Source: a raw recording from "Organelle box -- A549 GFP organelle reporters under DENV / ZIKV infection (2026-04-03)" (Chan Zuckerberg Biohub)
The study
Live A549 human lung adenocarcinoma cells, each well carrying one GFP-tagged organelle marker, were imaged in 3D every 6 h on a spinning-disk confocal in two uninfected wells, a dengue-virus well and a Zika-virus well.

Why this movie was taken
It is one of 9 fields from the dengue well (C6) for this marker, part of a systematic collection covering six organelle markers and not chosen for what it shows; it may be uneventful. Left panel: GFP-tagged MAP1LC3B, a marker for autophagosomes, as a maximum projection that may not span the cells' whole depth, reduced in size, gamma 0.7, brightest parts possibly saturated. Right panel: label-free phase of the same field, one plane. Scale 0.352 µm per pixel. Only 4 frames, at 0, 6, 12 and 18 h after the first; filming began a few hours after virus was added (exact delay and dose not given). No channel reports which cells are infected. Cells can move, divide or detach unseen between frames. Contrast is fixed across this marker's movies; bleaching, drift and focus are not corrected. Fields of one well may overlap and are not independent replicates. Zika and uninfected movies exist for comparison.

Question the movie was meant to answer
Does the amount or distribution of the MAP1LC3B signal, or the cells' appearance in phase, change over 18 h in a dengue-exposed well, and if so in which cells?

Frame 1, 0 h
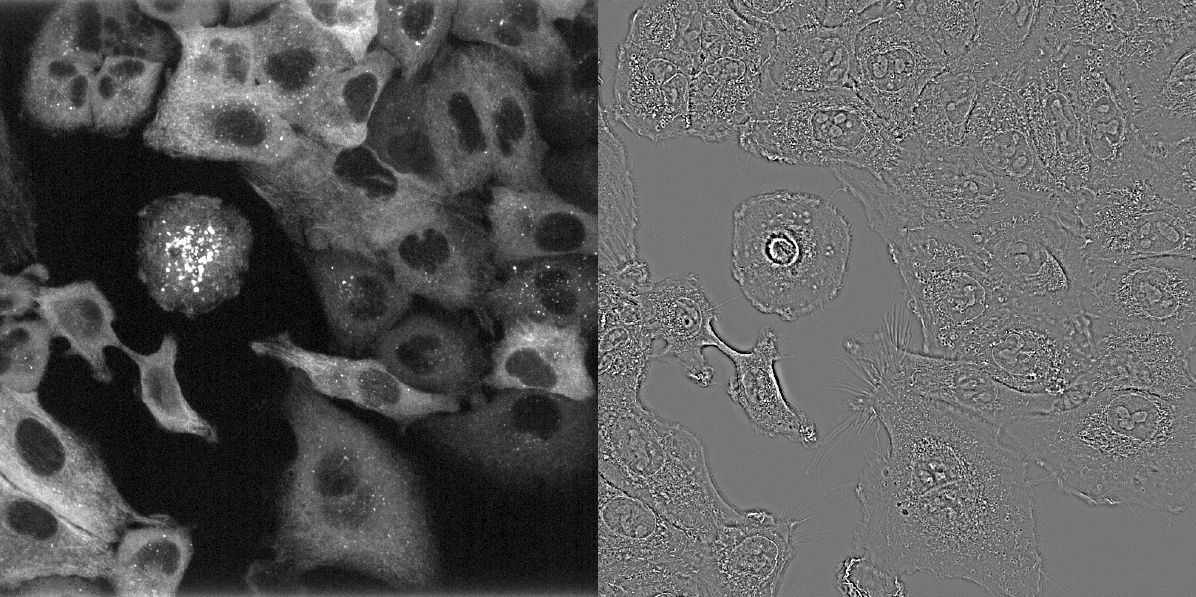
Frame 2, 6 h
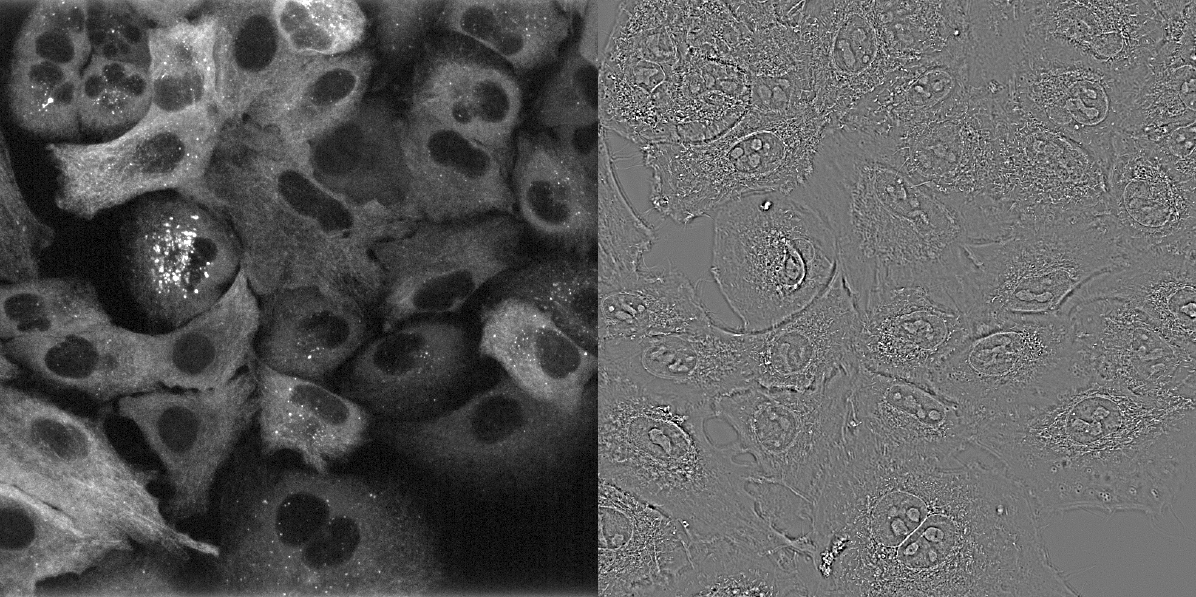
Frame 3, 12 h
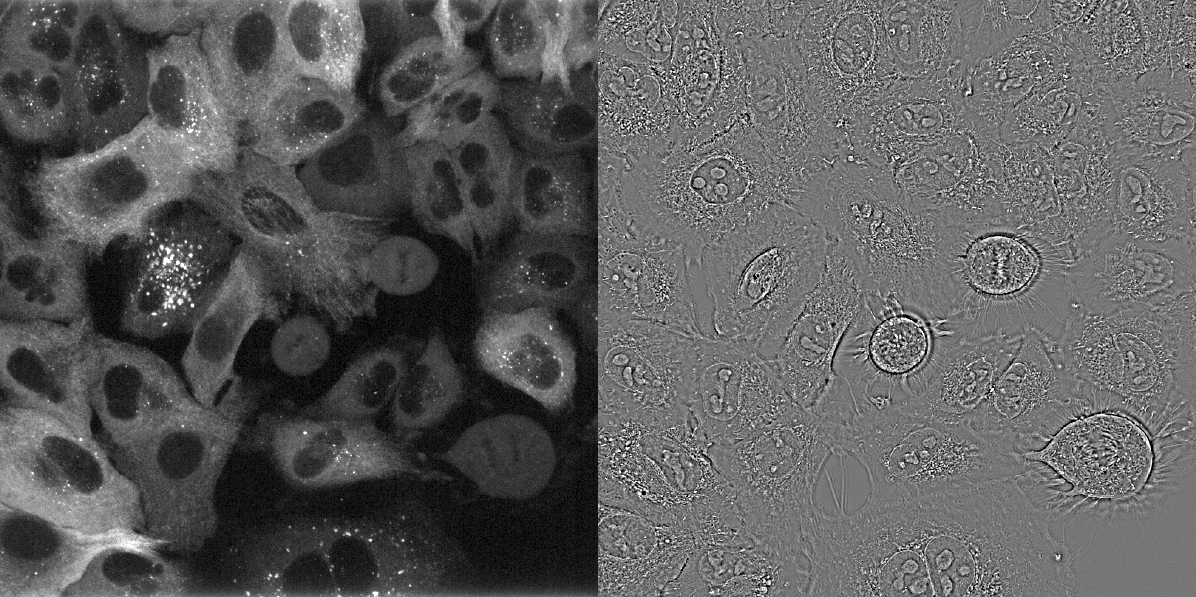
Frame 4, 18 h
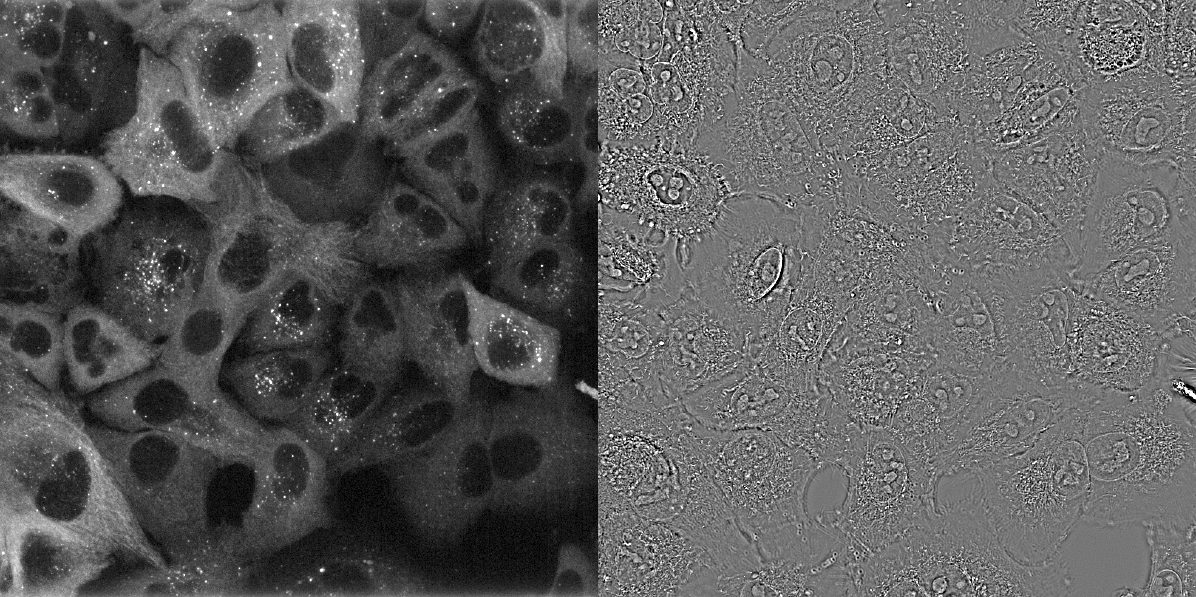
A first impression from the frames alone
One outlier cell carries an extreme LC3B load that falls as it spreads and regains neighbours. Seen: at 0 h this cell is alone, disc-shaped and ruffled all round, with its centre packed with large LC3B bodies. It stays heavily loaded at 6 and 12 h, then at 18 h, once flat and surrounded, its bodies are smaller and dimmer. Established: loss of matrix attachment can induce autophagy in epithelial cells, and isotropic disc-like spreading is typical of a newly attached cell. Inference: it may have detached, or been left by a dying neighbour, and re-attached shortly before filming, so the load would be a recovering anoikis-type response and not a viral one. Lysosomal block followed by partial clearance, or a cell inherently prone to aggregates, are alternatives.

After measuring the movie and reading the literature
One cell keeps, then loses, autophagy-marker bodies
In one lung-cancer cell, seen once in six movies, bright autophagy-marker bodies stayed abundant for 12 hours although neighbours had closed in by 6 hours, then about two thirds of the visible signal was gone at 18 hours, for a reason the movie cannot reveal.

The question is whether this cell is recovering from detachment, its autophagy load easing as it spreads and regains neighbours. What would decide it, its history before 0 h, was not filmed; nor were flux, lysosomes, infection or full depth. The cause is therefore untested, and everything below concerns one cell.

The outlier is real. At 0 h a lone, ruffled, disc-shaped A549 cell is packed with LC3B bodies carrying 30 % of the field's compact-spot signal. Its load is 364 units; 0 of 13 other isolated or sheet-edge cells in the six movies come near it (3-90). Its brightest pixels are saturated, so this is a lower bound.

The time course does not fit the story. The load is 364, 313, 318 and 108 at 0, 6, 12 and 18 h: nearly a plateau, then a threefold drop. With the coarsest smoothing the early decline is larger (27 %), but the late step remains. The cell covers about 1400 µm² already at 0 h and does not spread steadily. Neighbours occupy 76 % of its near surround by 6 h and 83 % by 12 h, before the loss. A delayed response to contact cannot be excluded.

Could processing have produced the fall? Field brightness is steady, spots elsewhere strengthen, and saturation would hide a fall. The cell's own spots are sharpest at 18 h, against defocus. The maximum projection may not span the cell, so bodies leaving the slab remain possible. The shrinkage is weaker evidence, because spots elsewhere shrink too. Three neighbours are moderately loaded at 18 h, but the gain around the cell covers at most about 40 % of its loss.

The cell keeps a refractile ring or lens throughout, most simply a domed or folded nucleus; an engulfed neighbour is not excluded. So it is not plainly flat at 18 h, and its dome at 0 h is weak evidence of recent attachment.

In 0 of 5 other movies does a matching cell appear. Among 16 coarsely matched six-hour steps of strong maxima, only this one falls threefold. Load rises without detachment in a dengue patch and, less strongly, in an uninfected well. Against an ordinary reading, both dengue fields exceed all three uninfected ones in bright load, but that is one well without an infection marker. The measure also overcounts bright cytoplasm: the Zika field's top score is a smooth cell.

The record reports nothing on this. The nearest paper opened links autophagy to both detachment and attachment, so the premise has no single direction. What is left as new is the timing in one cell, of modest interest. Denser filming, tandem LC3, a lysosome dye and full-depth stacks would be needed.

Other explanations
1. Recovering anoikis-type response after detachment and re-attachment (first reader), about 0.12. Test needed: film before 0 h, or replating; cannot be run. For: alone at 0 h, ruffled all round, central dome. Against: already about 1400 µm² at 0 h; load barely changes over 12 h attached and about 6 h of contact; 0 of 13 other isolated cells loaded (though none is known to have re-attached); dome persists. A delayed response is not excluded.
2. Virus-linked load, about 0.12. Test needed: infection marker; none. For: both of 2 dengue fields hold the highest bright loads (212, 225), against 84 or less in 3 uninfected fields. Against: highest at the first frame, then falls while DENV_6 rises; one dengue well.
3. Cell-in-cell or engulfed body, about 0.1. Test needed: z-stack or membrane stain; not available. For: persistent refractile lens, two adjoining dark holes in GFP at 6 h. Against: lens has a nucleolus-like body and overlaps a nuclear hole at 6 and 18 h, so a domed or folded nucleus is simplest; no LC3 rim.
4. Bodies leaving the projected slab, about 0.15, compatible with the others. Test needed: full depth; not available. Against: remaining spots are sharper than at 12 h. Sharp focus does not exclude it.
5. Division or transfer to neighbours, about 0.05. Against: area not halved, lens kept, neighbours gain too little.
6. Lysosomal block or reporter aggregates: inside the main reading, not separable with GFP alone.

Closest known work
Nearest opened: PMC5703610. In fibroblasts, LC3 lies near internalised collagen; it states that autophagy is induced by detachment (citing Fung 2008) and, conversely, by attachment. Same: adhesion and LC3 linked. Different: mouse cells, no time course of load in one cell. Left as new: only the timing in this 1 cell (plateau to 12 h, then a threefold fall), with no mechanism.
PMC3848819 (opened): dengue increases LC3 puncta in infected mouse brain, infection identified by NS1. Different: tissue, no single-cell loss.
PMC9138664 and PMC8748688 (not opened, abstracts): detached tumour cells induce protective autophagy. Different: no respreading cell.
PMC10907354 and PMC7563411 (not opened, abstracts): entosis, outer nucleus crescent-shaped; a lead for the lens only.
PMC6625982 (not opened, title and part of abstract): LC3-positive structures in autophagy-deficient cells, so puncta need not mean autophagosomes.
No paper was found on loss of a large LC3 load in a single re-attaching cell (a short search).

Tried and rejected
Field-wide bleaching or defocus: rejected. Defocus of this cell alone: rejected, its spots are sharpest at 18 h; leaving the slab is not. Saturation: would hide the fall. Blur of the 0 h cell lowers load and enlarges spots, unlike 18 h. Isolation as sufficient cause: 0 of 13 others loaded. Gradual fall with spreading or contact: against area and contact timing. Sharing with neighbours: too small to explain most of the loss. The ZIKV_6 top score: rejected as a real loaded cell on inspection. Cell-in-cell: not decidable.

